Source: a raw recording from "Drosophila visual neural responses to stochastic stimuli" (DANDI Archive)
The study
The authors image neurons of the motion-detection circuit in the optic lobe of living fruit flies during visual stimulation. They alter ion channel expression in single cell types to ask how the timing of excitatory and inhibitory inputs sets the speed tuning of the direction-selective T4 and T5 cells.

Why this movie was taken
It belongs to the control set, with no manipulation listed (Mi1_ArcLD, female); other flies express the sodium channel NaChBac in Mi1. Mi1 neurons, excitatory medulla inputs to T4, carry the voltage indicator ArcLight (dims slightly on depolarisation; excitation 930 nm). One grey fluorescence panel, brighter meaning more signal. The clip runs 0 to 59.69 s in 195 frames, each averaging 4 raw frames, about 0.31 s apart at the stated 13 Hz (a series header says 3 Hz, taken to be an error). It is an excerpt (raw frames 5321-6100 of 8498). The stimulus shown during it is not stored, and the scale is not recorded. Frames appear already motion-corrected, which can leave black margins and jumps; contrast is fixed, with 1 px smoothing and no bleaching correction. Averaging may hide fast changes, and voltage signals may be too small to see; horizontal stripes or uniform flicker are probably stray stimulus light.

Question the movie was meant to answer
Does ArcLight fluorescence in control Mi1 neurons change over time during a visual-stimulus session, and if so, where and how fast?

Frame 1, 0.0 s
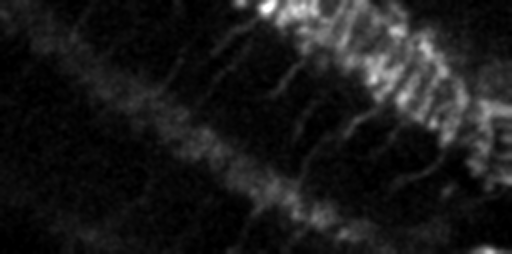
The tissue is the fly's medulla, where Mi1 neurons carry brightness signals toward the motion-detecting T4 cells. Each retinotopic column has one Mi1, with arbors in layers M1, M5 and M9-10. In earlier work, L1 lamina cells signal to Mi1 through inhibitory glutamate, so a light increment releases Mi1 from inhibition and depolarises it with a graded response. Its cholinergic terminals in M9-10 then excite T4 dendrites, where the timing of this excitation relative to inhibition shapes speed tuning. NaChBac in other flies tests that timing; this fly is a control.

The Mi1 arbors here form a brightly labelled layer of repeated columnar units, joined by thin neurites to a dimmer layer, with a hint of a third layer beyond. The spacing fits M1, M5 and M9-10, with the middle layer probably M5, but without visible cell bodies or a known orientation I cannot say which end is M1. The bright layer probably reflects denser ArcLight-bearing membrane or better focus, not a different voltage.

The neurons look intact and well labelled, but one frame gives no measure of their activity. Depolarisation would appear as slight dimming over time, and the stimulus at this moment is unknown.

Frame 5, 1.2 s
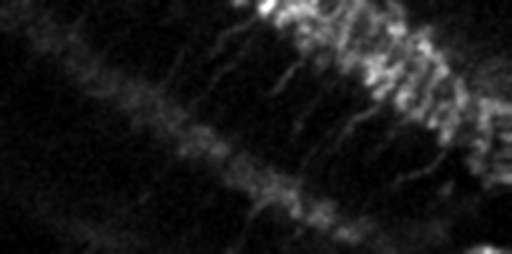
The Mi1 population shows no voltage response I can separate from noise over this 1.2 s: the bright arbor layer keeps its columnar pattern, and both it and the dimmer middle layer vary by only a few percent, without a steady trend. That does not mean the cells are silent. In earlier work, Mi1 responds to a light step with a graded, transient depolarisation lasting on the order of a hundred milliseconds, and ArcLight typically reports such signals as changes of a few percent. Averaging over about 0.3 s would dilute them further, and responses in different columns need not coincide.

One axon that reaches the middle layer loses roughly 40% of its signal at 1.2 s, with no matching change in the arbors or in the neurites beyond the middle layer. That is too large and too local for an ArcLight response. Over the same second the medulla slides sideways by roughly 3% of the spacing between neighbouring axons, so this fine process has probably moved partly out of the focal plane with the living tissue.

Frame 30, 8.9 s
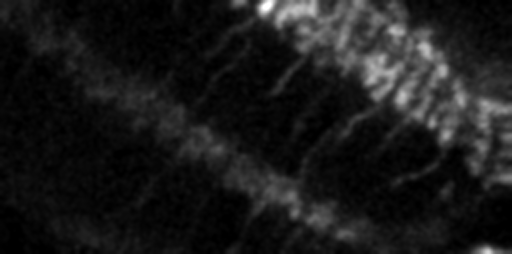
The Mi1 population still shows no voltage change I can separate from noise. Over these 7.7 s, the same columnar units persist in the bright arbor layer, and their small brightness changes go up and down without a clear trend. The dimmer middle layer also holds roughly steady. This argues against a large, lasting change in membrane potential shared by all columns, but not against small or brief graded responses, or ones that differ between columns.

The axon that faded at 1.2 s returns almost at once and can then be followed nearly to the middle layer for most of the interval, so it was only briefly lost, not retracting. The other thin axons flicker too, but mostly by about the photon noise expected from such fine processes, so their flicker says little about the cells. The medulla itself keeps shifting by a few percent of the axon spacing. Haemolymph flow or muscle movement probably drives this; with no record of either, that is a guess.

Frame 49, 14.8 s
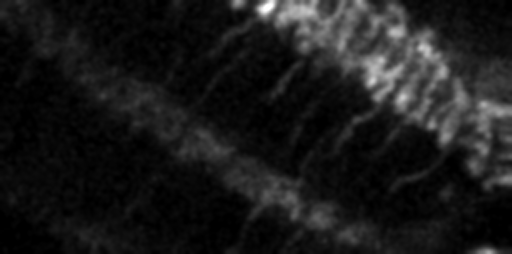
The Mi1 arbors dim together for about a second. From 13.5 to 14.2 s the bright layer sits about 3% below its level of the preceding seconds, at the curved end and along the straight part alike, and the middle layer falls by a similar amount. The bright layer has recovered by 14.5-14.8 s, while the middle layer drops further, to about 5% down. ArcLight dims on depolarisation, and a few percent is the right size, so a shared response is possible. It begins before the medulla slides noticeably, which happens from 14.2 s and reaches about 3% of the axon spacing by 14.8 s. But layers of the same cells should recover together, and here they do not, so a change in focus may contribute. Without the stimulus record I cannot decide.

One columnar arbor near the curved end looks fuller by 14.8 s. Voltage alters an arbor's brightness, not its outline, so that change fits the slide, which brings slightly different membrane into view.

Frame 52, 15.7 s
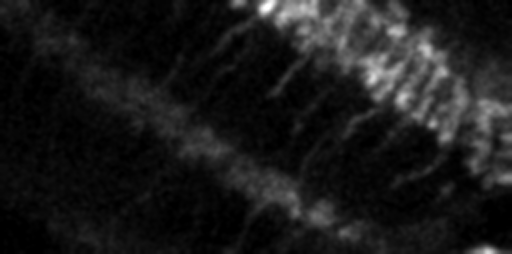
The Mi1 layers change by several percent here, but not in step. The bright arbors dim by about 4% at 15.1-15.4 s and regain about half of that by 15.7 s. The middle layer is already low at 14.8 s, stays low through 15.4 s and is back at its usual level by 15.7 s. Mi1 is thought to signal with graded potentials that spread along a short neurite, so one depolarisation should dim both sets of arbors together. The mismatch points at least partly to movement, and the medulla is indeed farthest out of place at 15.1 s, by about 3% of the axon spacing, and largely back by 15.7 s.

The axon nearest the curved end follows that movement: it loses about a quarter of its signal by 15.4 s and returns to full strength by 15.7 s, when several other axons also sharpen. The fuller curved-end arbor loses its fullness over the same frames. Tissue sliding through the focal plane explains these reversals best, though a small column-specific voltage response could lie beneath them.

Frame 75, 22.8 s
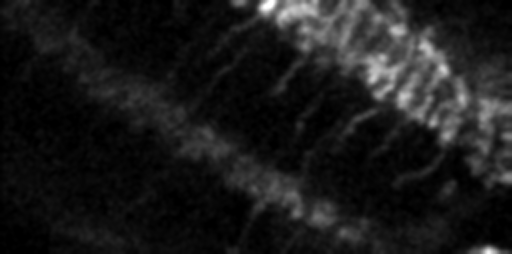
The Mi1 population returns to its earlier brightness and then climbs slightly: in the last 3 s the bright arbors and the middle layer are each about 1-2% brighter than over 16-20 s, and both the curved end and the straight part share the rise. ArcLight brightens on hyperpolarisation, so a small shared shift is possible. In earlier calcium imaging, Mi1's response to a light step peaks and then settles to a sustained plateau rather than vanishing (PMC13211874), so lasting changes are not ruled out by its physiology. However, the medulla is also drifting sideways by then, reaching about 3% of the axon spacing by 22.8 s, and a slightly different focus would do as well.

The thin axons between the layers come and go from frame to frame, mostly by about the photon noise expected of such fine processes. In the curved-end arbor, the outer edge alternates between diffuse and compact. Neither pattern indicates growth or a voltage signal.

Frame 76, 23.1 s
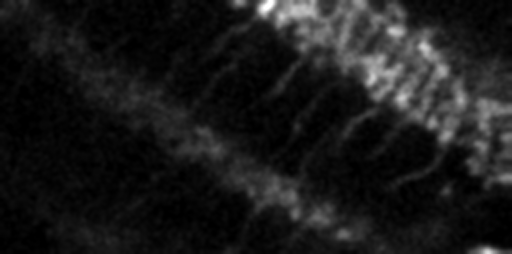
The Mi1 tissue makes a quick sideways slide within this single 0.3 s step, by about 4% of the spacing between neighbouring axons. Arbors toward the curved end become about 4% dimmer and softer, while the rest of the bright layer keeps its brightness. Dimming is the direction ArcLight takes on depolarisation, but a potential change would not redraw an arbor's branches, and here fine branches that were distinct merge or break. Movement therefore probably explains most of the change, with a local depolarisation possible beneath it.

The thin axons add little, since none of them changes in this step by more than its photon noise allows. The slide is uneven: the middle layer moves more than the curved-end arbors, and the far end of the bright layer hardly moves. The living medulla thus seems to rotate or bend slightly rather than move as one block, so arbors and axons of the same cells need not shift together.

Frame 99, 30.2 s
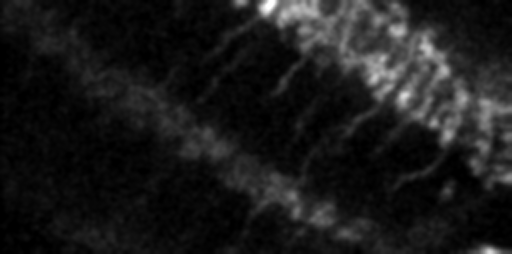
The middle-layer arbors of Mi1 dim by about 4% from roughly 24 to 26.3 s and are back to their usual level by 26.8 s. The curved-end arbors stay about 2% low over the same seconds and then recover, while the straight part of the bright layer changes little. A depolarisation would have this sign and size, and the dip resembles the one near 14 s. In both, though, the medulla lies displaced in the same direction, so slow tissue movement through the focal plane is at least as likely. Without a voltage-insensitive marker the two cannot be separated.

This matters for the comparison with NaChBac-expressing Mi1: in other fly neurons that channel produces depolarisations lasting over 100 ms (PMC12487611), and movement alone can apparently mimic changes of a few percent.

The neurite running from the middle layer toward the third layer weakens at about 24-25 s and is clearer again by 26.5 s, alongside the dip. Mi1's links between its layers seem to shift in and out of focus with their arbors.

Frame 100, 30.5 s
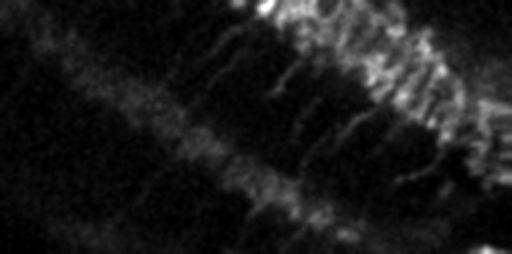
The Mi1 tissue makes another quick sideways movement in this 0.3 s step, about 5% of the axon spacing, with no voltage response I can separate from it: brightness in both layers changes by less than 2%. The step undoes a displacement that lasted only one frame, at 30.2 s, so the medulla jerks aside and returns within about 0.6 s. A twitch of nearby muscle or a brief pressure change could do this, which is a guess.

The movement is uneven. Near the curved end, several arbors shift relative to their neighbours, dark gaps between branches change shape, and the middle layer moves almost three times as far, while arbors further along barely move. The thin neurites show no change beyond their photon noise. Uneven displacement suggests that the tissue rotated or deformed slightly, or moved during the scan, so whole-frame motion correction could not fully remove it. A few-percent ArcLight signal measured at a fixed spot would be unreliable here.

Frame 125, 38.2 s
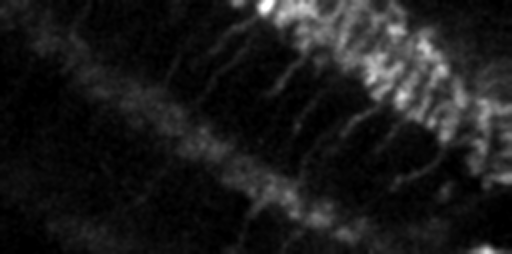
The middle-layer arbors of Mi1 dip again, by about 3% at 35.3-36.8 s, and the straight part of the bright layer falls by 1-2% with them; both recover by 37-38 s. This is the third such dip, about 11 s after the last, and each has come while the medulla lies displaced in the same direction. A slow bodily movement that carries the arbors slightly out of focus would explain that. A stimulus repeating at a similar interval could also depolarise the cells and dim ArcLight, and without its timing I cannot exclude it.

Between dips, both layers return to their earlier levels, so any photobleaching is modest.

One axon leaving the bright layer near the curved end becomes about 10% brighter around 35 s and keeps about half of that through 38.2 s, while the long axon that reaches the middle layer is about a tenth weaker than its average. Such opposite changes in neighbouring cells of one type fit a slow drift or tilt of the tissue better than voltage.

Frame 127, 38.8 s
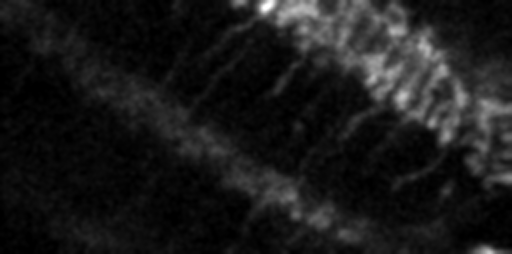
The whole bright Mi1 layer dims by nearly 6% between 38.5 and 38.8 s, the largest one-frame fall so far, and the middle layer drops by about 3%. The fall is shared by the curved end and the straight part, deepest between them, so it is not just a matter of a few bright patches. A brief depolarisation common to many columns would dim ArcLight in this way. However, branch outlines blur in the same frame, and some of the dark tissue that carries no arbors brightens a little, which membrane potential would not cause. The tissue barely changes position between frames, so a jerk or depth shift within the averaged frame, smearing the arbors, is the more likely cause. A smaller voltage response beneath it cannot be excluded.

The thin axons between the layers mostly weaken slightly or hold, none by clearly more than its photon noise. The small bright spot on the mid-row axon stays in place, while its fainter neighbouring stretches are hard to see.

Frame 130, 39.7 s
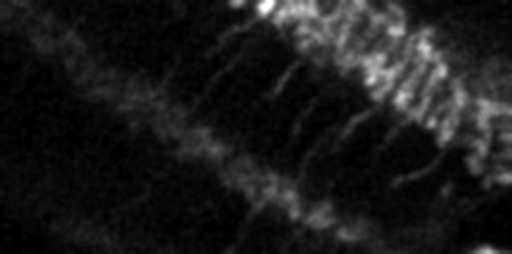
The bright Mi1 layer regains almost all of its lost signal by 39.1 s, within a single frame, and the middle layer is back by then too. By 39.7 s both are slightly above their average and the branches are sharp again. A depolarisation lasting less than about 0.3 s, followed by repolarisation, would look like this, but so would one smeared frame, and the return of crisp branches together with the signal favours movement.

The medulla also shifts from side to side by up to about 3% of the axon spacing between successive frames, out at 39.1 s, back at 39.4 s and out again at 39.7 s. Some curved-end arbors regain compact bright patches and sharper dark gaps during these shifts. The thin axons change by no more than their photon noise, so they give no evidence of a tilt or of local voltage differences. The neurons appear stable; what moves is mainly the tissue that holds them.

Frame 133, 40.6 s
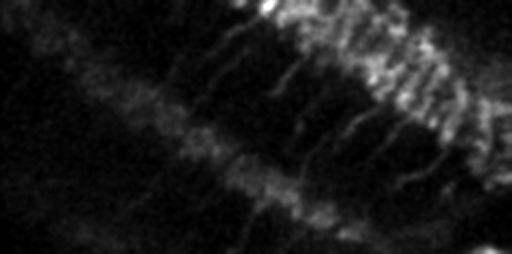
The Mi1 tissue slides sideways between 40.0 and 40.6 s by about 5% of the axon spacing, and this explains most of what varies. At the inner edge of one curved-end arbor, a compact patch is 13-20% brighter than its average at 40.0-40.3 s and about 12% below it at 40.6 s. ArcLight brightens on hyperpolarisation, which in earlier work follows a light decrement in Mi1, but such a large swing in one small patch, with a change of outline as the tissue moves, is more likely membrane passing through view.

The curved-end arbors as a group are also 2-3% above their average level over this 0.9 s, and the middle layer is up by a similar amount, while the straight part of the bright layer is not. That could be a small hyperpolarisation of some columns or a better focus at that end. The thin axons hold their courses within photon noise; the spot on the mid-row axon brightens at 40.3 s, and the faint stretch beside it does not shrink.

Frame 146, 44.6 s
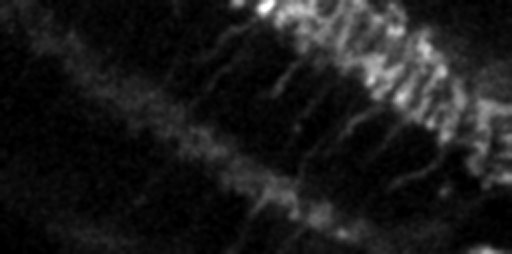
The curved-end Mi1 arbors stay about 3% brighter than their average for most of these 4.0 s, and the middle layer about 2% brighter, while the straight part of the bright layer hardly changes. The rise outlasts the flicker between frames. Compared with 9-15 s, the curved-end arbors are now 6-7% brighter, and the increase is spread over nearly all of their area rather than confined to a few patches. ArcLight brightens on hyperpolarisation, so a small lasting shift in these columns is possible. A slow change of focus at that end is at least as likely, because the medulla has also moved: it stays displaced sideways after 40.6 s for about 2 s, then swings back and forth.

The branch pattern itself is kept. One column's inner tip goes from compact to softer and back without its whole arbor following, which refocusing explains better than a graded potential. The axon nearest the curved end stays traceable throughout, and the fainter ones vary within photon noise.

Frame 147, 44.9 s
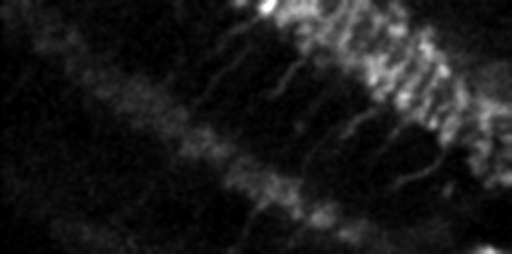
The Mi1 tissue makes the largest sideways slide seen so far in this 0.3 s step, almost 6% of the axon spacing. The bright layer dims by about 3%, most in its middle stretch and least at the curved end, while the middle layer does not change. A depolarisation shared along these short cells should dim both layers, so membrane leaving the field of focus explains the fall better, though a small local voltage signal could still be hidden.

In the curved-end arbors, one column's bright inner tip goes from elongated to compact, its neighbour's tip becomes broader, and the outermost arbor loses some of its sharp branches, which fits re-sectioning of the same cells. The middle layer again moves further than the bright arbors, as in the earlier quick steps, so the tissue seems to rotate or bend about a point near the far end of the bright layer. Among the axons, the stretch of the mid-row one near its arbor weakens, and the rest hold within noise.

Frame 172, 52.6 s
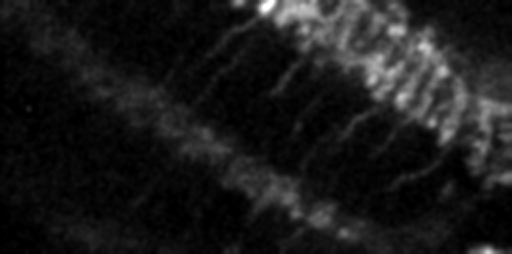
The middle-layer arbors of Mi1 dip once more, by about 3-4% around 48.4-49.6 s, and recover by 52 s after a second shallow low near 51 s. The bright arbors change less. This is the fourth such dip, after those near 14, 25 and 36 s, so they recur every 11-13 s, and again the medulla is displaced in the same direction, by 2-3% of the axon spacing. A slow repeated body movement is the simplest explanation, because the arbors lose signal just when the tissue is out of place. A stimulus repeating at that interval, depolarising Mi1 each time, remains possible, and four dips are too few to prove a rhythm.

The curved-end arbors keep their parallel branches, though they lose most of their earlier brightening by about 50 s. The outermost arbor's outer branch and inner tip look joined in the last frame, but the bridge between them brightens by little more than its usual frame-to-frame scatter. Stripes in the arbor at the field's edge are probably a motion-correction or light artefact, not branches.

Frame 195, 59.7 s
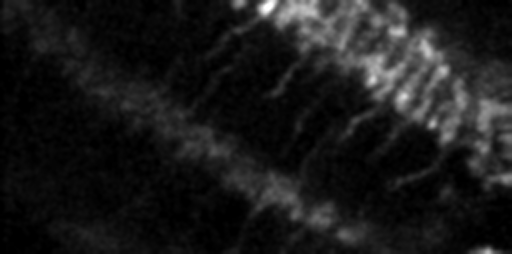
The Mi1 population ends the clip close to its starting brightness, so there is no net bleaching. The bright arbors and the middle layer both hold within about 2% over these 7.1 s. The outermost arbor's outline varies only within its usual scatter.

Some slow changes do outlast the flicker. Over the last 20 s the curved-end arbors average about 4% brighter than over the first 20 s, while the straight part of the layer is unchanged. Between the layers, two axons are now nearly 20% brighter than in the first 9 s, and the long one reaching the middle layer is about 20% dimmer. Opposite trends in neighbouring cells of one type fit a slow tilt or drift of the medulla better than voltage, which should not change thin axons so much.

Several faint neurites leave the far side of the middle layer toward the third layer, fitting Mi1 axons that run on between M5 and its neighbouring arbor layer.

Brief, column-specific graded responses remain untested without stimulus timing and averaging over repeats.

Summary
Mi1 neurons carry graded brightness signals through the medulla, one cell per column, and excite T4 dendrites. In earlier work, a light increment depolarises them, which dims ArcLight slightly. The labelled cells here form a bright layer of columnar arbors, joined by thin axons to a dimmer layer, probably M5, with a faint third layer beyond.

From 0 to 59.7 s the arbors kept their pattern and, on average, their brightness, but they were not perfectly steady. The middle layer dipped by about 3-4% for one to three seconds near 14, 25, 36 and 49 s, each time while the medulla lay displaced in the same direction. The curved-end arbors were 6-7% brighter at 39-45 s than at 9-15 s. At 38.8 s the whole bright layer dimmed by nearly 6% for one frame. Quick sideways slides of 4-6% of the axon spacing came at 23.1, 30.5 and 44.9 s. Movement explains much of this; a voltage contribution cannot be excluded. Most frame-to-frame flicker in the thin axons was about as large as photon noise.

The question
Partly. ArcLight in these control Mi1 cells does change, by a few percent. The changes are fast (within 0.3 s, shared across the bright layer), slow (one to three seconds, strongest in the middle layer) and very slow (over tens of seconds, in the curved-end arbors and some axons). They exceed photon noise, which is only about 0.5% per frame for a whole layer. There was no net fall over the minute, so bleaching was negligible here, whereas two other control flies lost about 3% and 16% in the same time.

Whether any of this is voltage remains unanswered. The slow dips follow tissue displacement, and the one-frame fall comes with blur. Stimulus-driven responses, their location and their speed cannot be tested, because frames are averaged over about 0.3 s and stimulus times are missing.

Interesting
1. The middle-layer dips recur every 11-13 s. A slow repeated body movement is the likelier cause, because displacement goes with them; a repeating stimulus is possible. Four dips do not prove a rhythm. Aligning the trace to the stimulus record and to a voltage-insensitive second label would decide.

2. The mid-row axon carries a compact bright spot at the same place all through the clip, about one and a half times as bright as the stretch beside it. It could be a small swelling or a fixed bend along the viewing axis. Its permanence is clear, its nature is not; a high-resolution stack or electron microscopy would tell.

3. The quick slides are uneven: the middle layer moves two to three times as far as the curved-end arbors, and the far end of the bright layer hardly moves. The living medulla may rotate or bend, perhaps from muscle or haemolymph movement. I am confident of the movement but not of its source. Fast volumetric imaging while recording muscle and heart activity would test this.

